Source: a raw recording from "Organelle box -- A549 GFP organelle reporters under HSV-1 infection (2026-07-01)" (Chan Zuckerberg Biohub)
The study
Live A549 human lung adenocarcinoma cells, each well carrying one GFP-tagged organelle marker, are left uninfected or infected with mCherry-tagged herpes simplex virus 1 (HSV-1) and imaged on a spinning-disk confocal every 3 h.

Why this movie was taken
It is one of 16 infected fields (well B5, MOI 3) for this marker; 9 uninfected fields (well A5) are the control. The collection follows organelle reporters alongside infection; this field was not chosen for what it shows and may be uneventful. Top left: GFP-tagged G3BP1, a stress-granule marker (maximum projection, which may not span the cells' whole depth). Top right: label-free phase. Bottom left: viral mCherry, which fills infected cells. Bottom right: Hoechst (DNA). The last three are single planes. Seven frames, at 0, 3, 6, 9, 12, 15 and 18 h after virus was added; 0.351 µm per pixel. Cells can move, divide or detach unseen between frames. Fluorescence is shown at gamma 0.7 with fixed contrast; the brightest parts can saturate. Bleaching, drift and focus are uncorrected. Fields of one well may overlap and are not independent replicates.

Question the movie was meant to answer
Do G3BP1 distribution, cell shape, nuclei and viral mCherry signal change over 18 h after virus is added, and if so when and in which cells?

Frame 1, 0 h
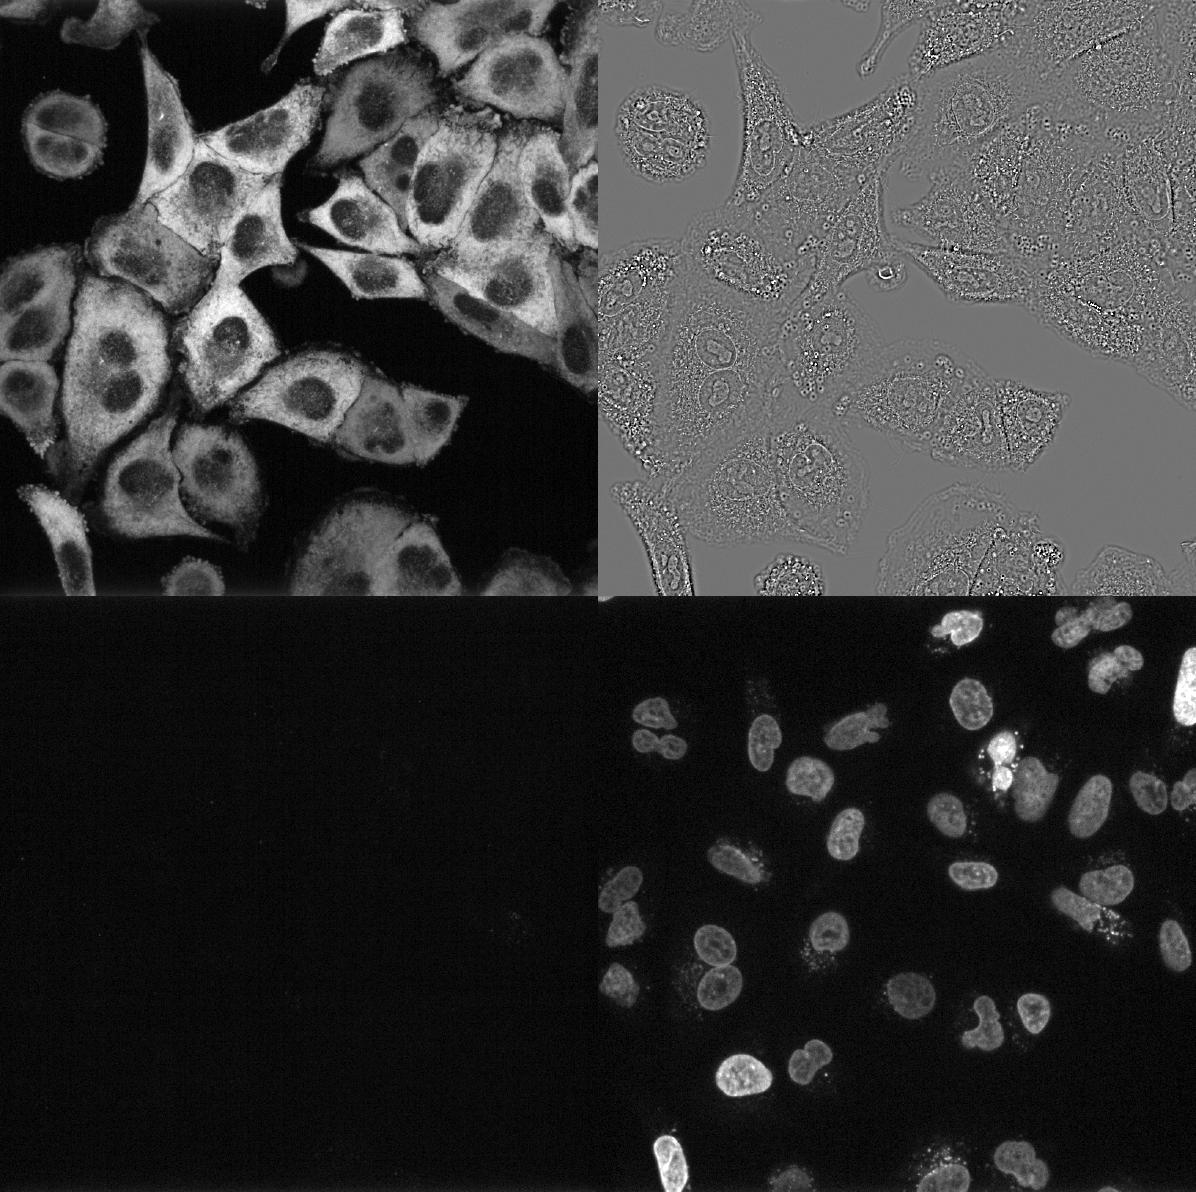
G3BP1 is an RNA-binding protein that normally stays dispersed in the cytoplasm. When stress kinases such as PKR phosphorylate eIF2α and translation stalls, untranslated mRNAs are released from polysomes, and G3BP1 binds them and condenses into stress granules. HSV-1 makes double-stranded RNA that can trigger PKR, but in other work its proteins ICP34.5, Us11 and vhs counter this pathway (PMC6821131), so infected cells may or may not form granules. The virus replicates its DNA in the nucleus, which usually enlarges replication compartments and pushes host chromatin aside. The experiment asks which of these responses appear, and whether they track with viral mCherry cell by cell.

At 0 h the A549 cells look unstressed. G3BP1 fills the cytoplasm as a fine haze and is largely excluded from nuclei, with at most a few small specks; its level varies between cells, probably from uneven reporter expression. No cell shows mCherry above background, as expected before viral genes are expressed. Most cells are spread, in contact with neighbours and bordering open gaps. Several are binucleate or have lobed nuclei, one rounded body is a pair of cells pressed together along a straight border, and one cell has compact, Hoechst-bright nuclei. These irregularities therefore precede any visible infection. Hoechst specks outside nuclei are probably dye held in lysosomes.

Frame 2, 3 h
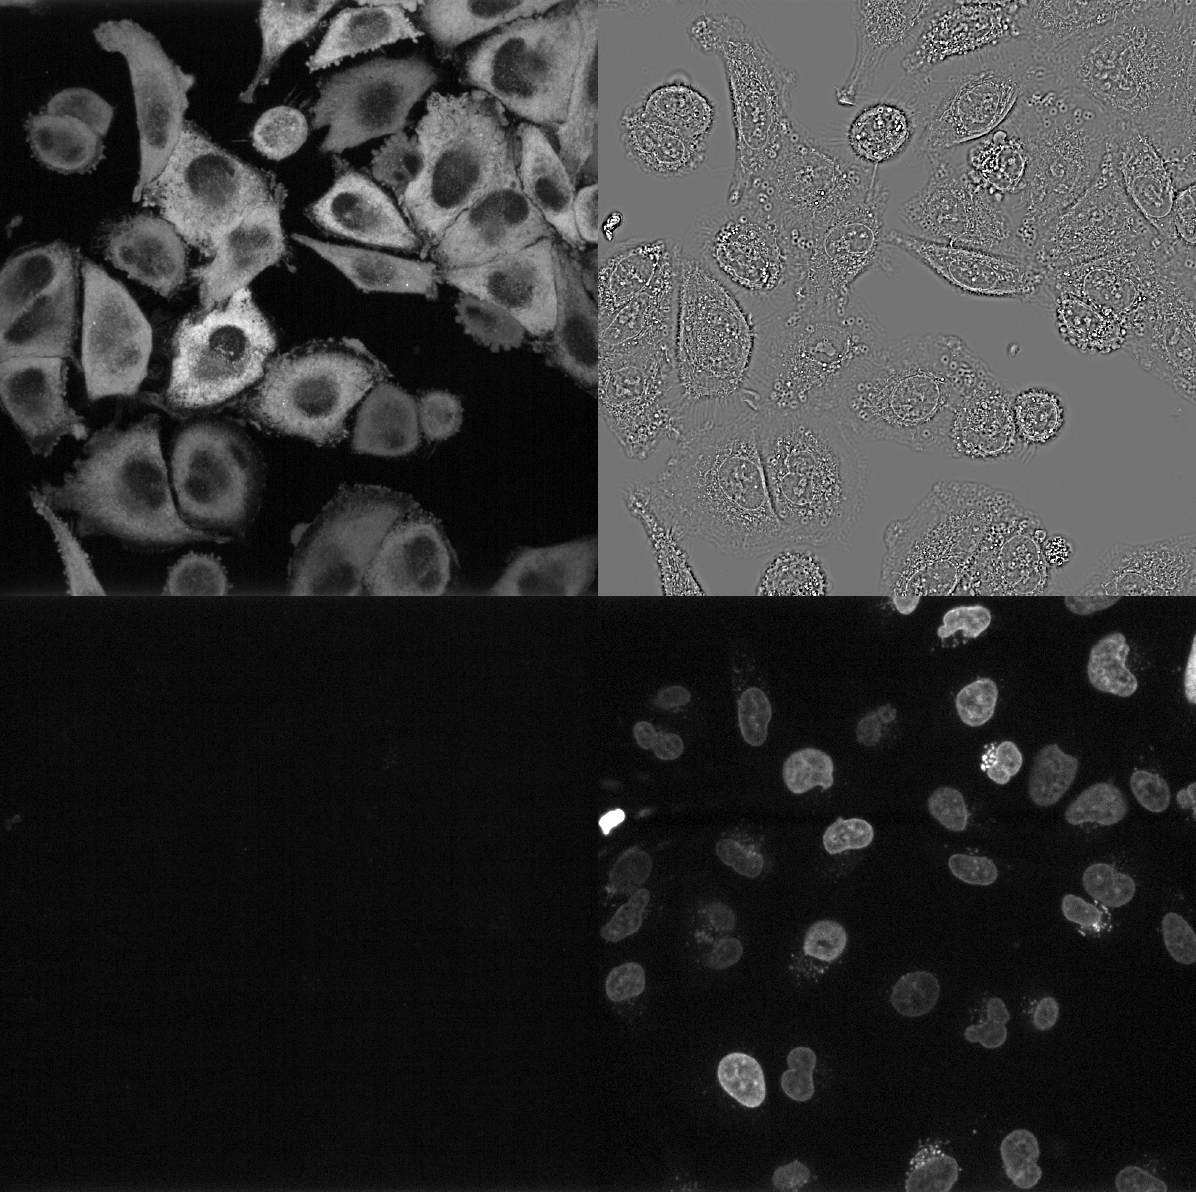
Several A549 cells have pulled in their edges by 3 h, but none shows mCherry above background or a clear stress-granule response. A cell in the upper cluster has rounded up around a lobed, uncondensed nucleus, which argues against mitosis. Others have shrunk away from neighbours, leaving spiky or scalloped margins, and the large binucleate cell has become narrow. Weaker adhesion plus actomyosin contraction would do this. In three uninfected fields the cells instead spread and covered more ground over the same three hours, so the retraction belongs to the infected well; early infection before detectable mCherry is the likely trigger, although another constituent of the inoculum or a difference between wells could contribute.

G3BP1 stays diffuse, with only a few tiny specks, as in one elongated cell. Nuclear exclusion looks weaker in the contracted binucleate cell, probably because it thickened: the projection overlays cytoplasm on nuclei, which are also dimmer in the single Hoechst plane. One central cell now stands out for its bright, granule-free G3BP1, but its level has not risen; its neighbours have dimmed around it, so the difference probably reflects reporter expression.

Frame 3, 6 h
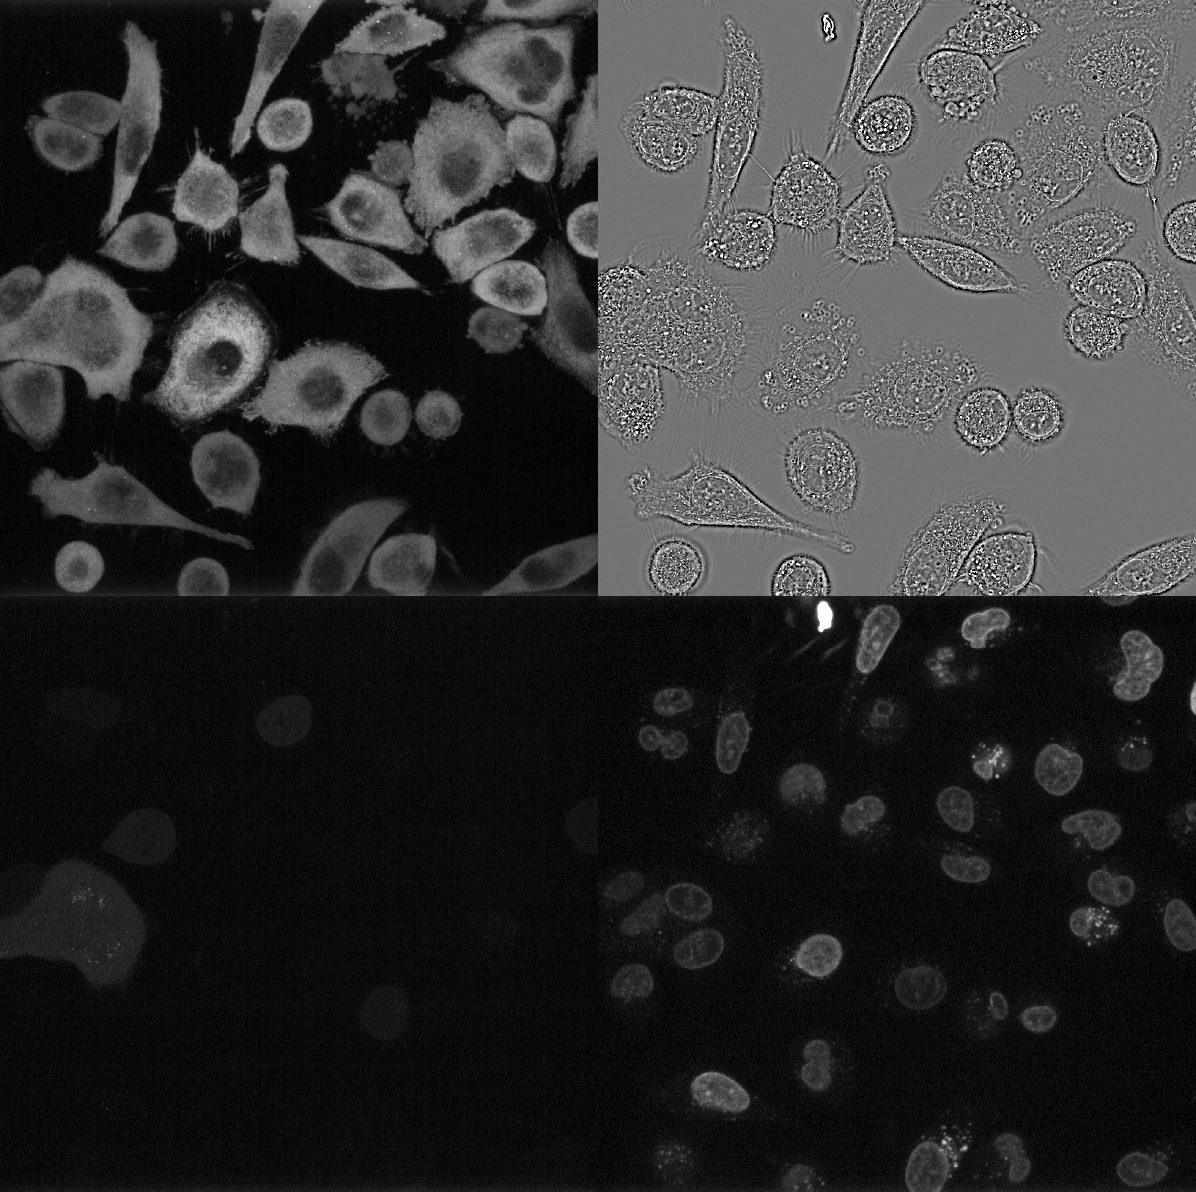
Viral gene expression becomes detectable by 6 h, over about a sixth of the cell area, while contraction has spread through much of the field. mCherry is strongest, though still weak, in the flat multinucleate cell at the left edge, with specks over two of its nuclei. A few rounded or contracted cells carry fainter signal. The large cell covers ground where the narrowed binucleate cell and its neighbour had a clear border at 3 h, and several nuclei lie beneath it. HSV-1 glycoproteins can fuse cells, so this may be an early syncytium, but respreading over a neighbour is also possible.

Many contracted cells, some trailing retraction fibres, lack visible mCherry. Rounding therefore does not require detectable reporter; sub-threshold infection remains possible, and uninfected cells kept spreading. One mCherry-negative cell in the upper cluster, spread around a single intact nucleus at 3 h, appears now to be rounded and blebbing, with Hoechst in several small bodies and G3BP1-containing scraps left beside it. It may be dying or leaving a faulty mitosis.

G3BP1 stays diffuse, with only tiny specks in mCherry-positive and mCherry-negative cells alike. The central G3BP1-bright cell is still mCherry-negative, spread and granule-free, and its G3BP1 has dimmed. Continued dispersal fits viral suppression of PKR signalling, or simply no trigger yet.

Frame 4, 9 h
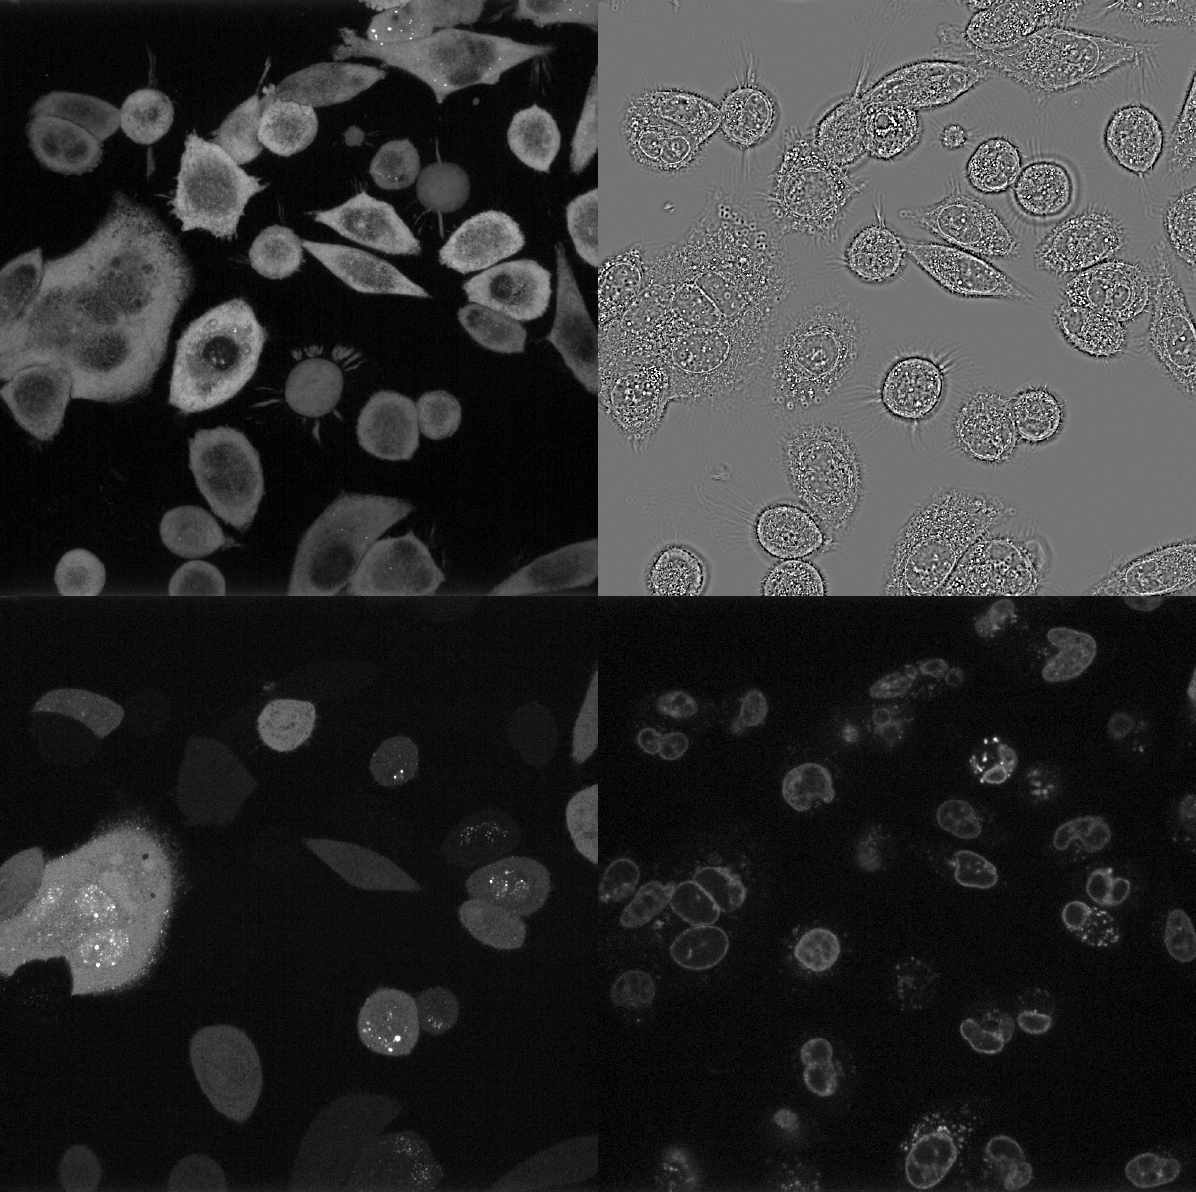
By 9 h HSV-1 gene expression has risen steeply but asynchronously: mCherry now covers about two-thirds of the cell area, yet touching neighbours differ sharply, as in the upper-left pair. Expression is strongest in the large multinucleate cell, which now covers the site of the mCherry-positive neighbour beside it at 6 h and shows an additional nucleus there, with continuous cytoplasm. This strengthens the case for virus-driven fusion, although its upper-left neighbour keeps a dark border and lower mCherry.

mCherry puncta overlie nuclei in this and several other cells, perhaps marking nuclear sites of viral assembly if the tag is on a structural protein. Many infected nuclei show a thin Hoechst rim around a dim interior, as expected when expanding replication compartments push chromatin outward (PMC6832731).

G3BP1 stays mostly diffuse even in strongly mCherry-positive cells. The clearest granules, several in one upper cell and a few specks in the central G3BP1-bright cell, occur without clear mCherry, consistent with viral suppression but not proof.

Two formerly spread, still mCherry-negative cells have rounded onto retraction fibres, with uniform G3BP1 and no intact nuclear outline, so they are probably in mitosis. Their Hoechst lies in scattered clumps, whereas many mitotic cells in uninfected fields show a compact plate or paired sets, so chromosome alignment may be failing.

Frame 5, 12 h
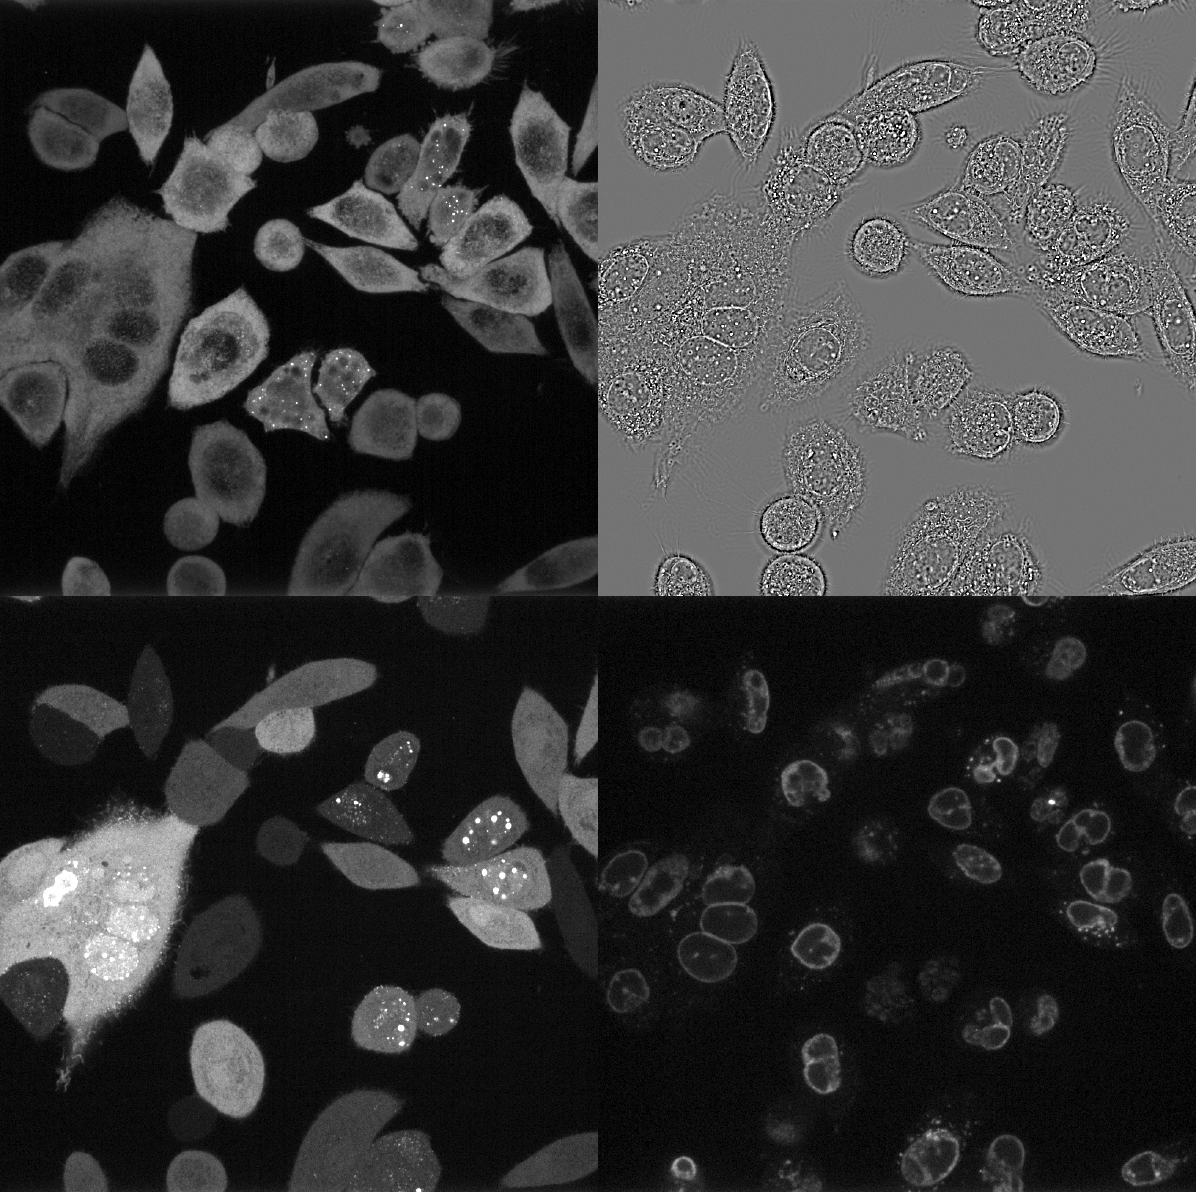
HSV-1 gene expression spreads and strengthens by 12 h, while the clearest G3BP1 granules form in cells without detectable mCherry. The two probable mitotic cells are each replaced by two respreading, granule-filled cells, so they probably divided. Each daughter holds roughly 10 to 20 bright granules, and its Hoechst is split among several small bodies, some matching round G3BP1-free areas: probable micronuclei.

In other work, cells that make the viral protein ICP0 before mitosis lose centromere function, stall and divide without segregating chromosomes (PMC3447814). Sub-threshold infection could therefore explain these daughters. Mitotic mixing of nuclear and cytoplasmic RNA can activate PKR (PMC11263572), and RNase L-dependent G3BP1 bodies are an alternative (PMC7008361).

The upper cell loses most of its granules while still mCherry-negative, so granules can disappear without visible viral expression. The central G3BP1-bright cell gains weak mCherry and a clear Hoechst rim but still has only small G3BP1 specks, so neither case demonstrates suppression.

The multinucleate cell and its upper-left neighbour now match closely in mCherry and their border is blurred, but a notch and faint margin remain, so fusion there is unproven. Nuclear mCherry foci enlarge in several cells, probably as viral products accumulate. Other rounded cells respread despite gaining mCherry, so contraction is reversible.

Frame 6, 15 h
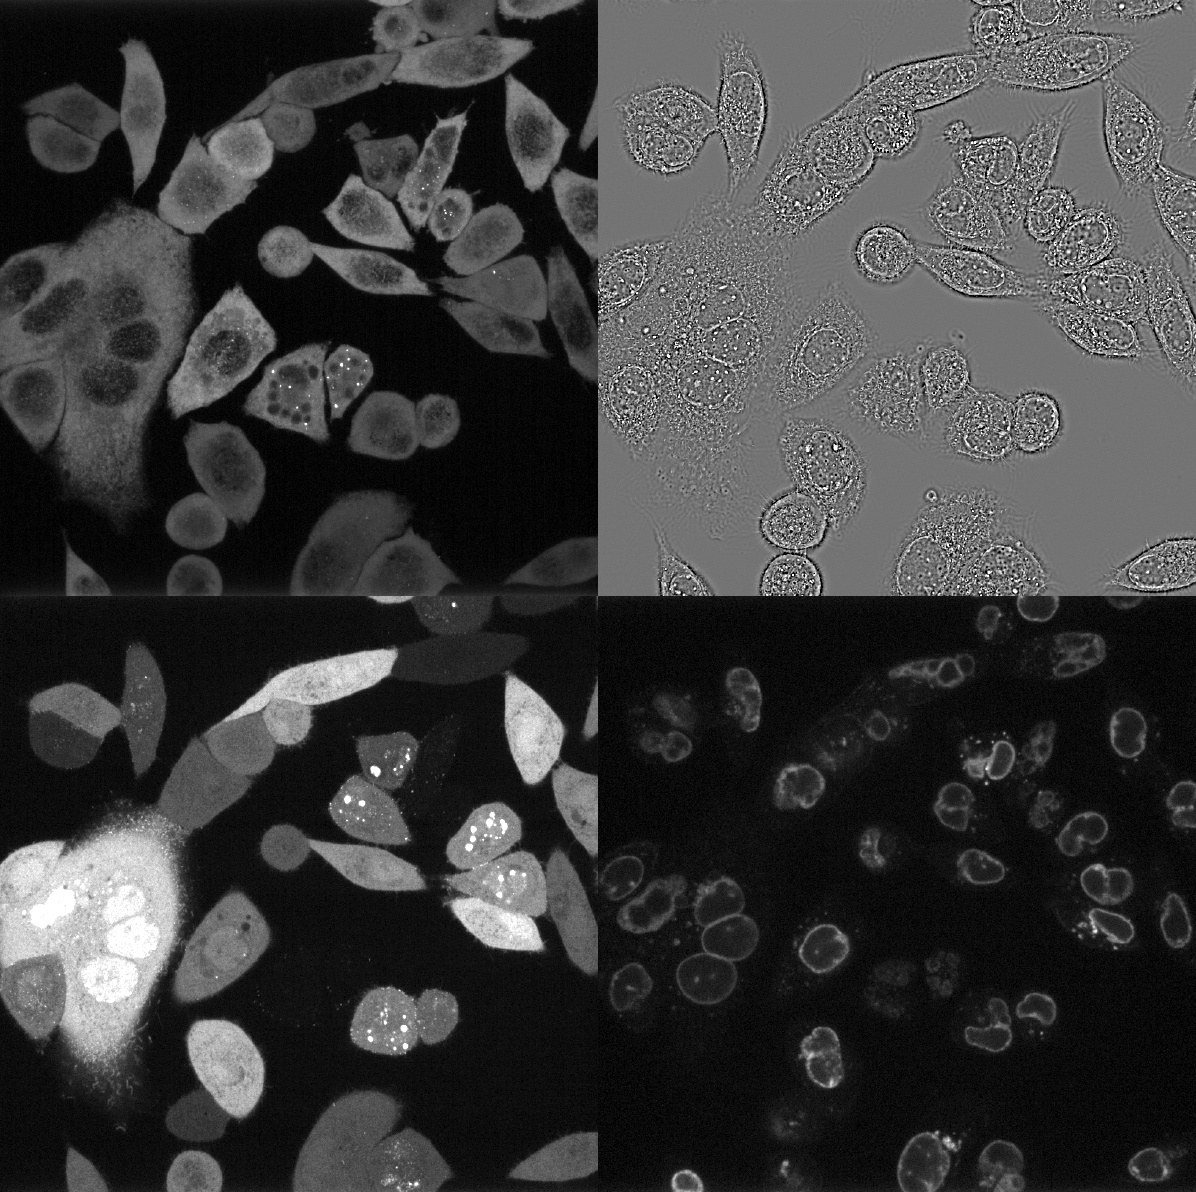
HSV-1 expression keeps climbing, and the G3BP1 response stays largely confined to cells with little or no mCherry. The lower pair of probable daughters still contains granules and lacks cell-filling mCherry. Round G3BP1-free areas have become more distinct, and Hoechst is divided among several small bodies in both, so these are probably micronuclei left by faulty mitosis, though some holes could be vacuoles. The upper pair also retains granules, although its elongated member shows faint mCherry. Across the four cells bright granules fall by about half, so the response is fading while viral signal is still minimal. It has outlasted mitosis but may be resolving without strong viral expression.

The central G3BP1-bright cell gains more mCherry, including in its nucleus, and keeps only small G3BP1 specks. Two right-hand cells with nuclear foci each lose about a third of their cytoplasmic G3BP1. In the lower one, still spread, G3BP1 also becomes nearly uniform across nucleus and cytoplasm, although the Hoechst rim remains intact. Viral host shutoff could lower synthesis, and altered nuclear transport or RNA binding could let G3BP1 enter the nucleus; thickening in projection may contribute.

In the multinucleate cell, nuclear mCherry foci merge into nearly filled, partly saturated nuclei as viral product accumulates. The cell spreads along its lower edge, but its lower-left neighbour keeps a clear border, so contact alone has not caused fusion.

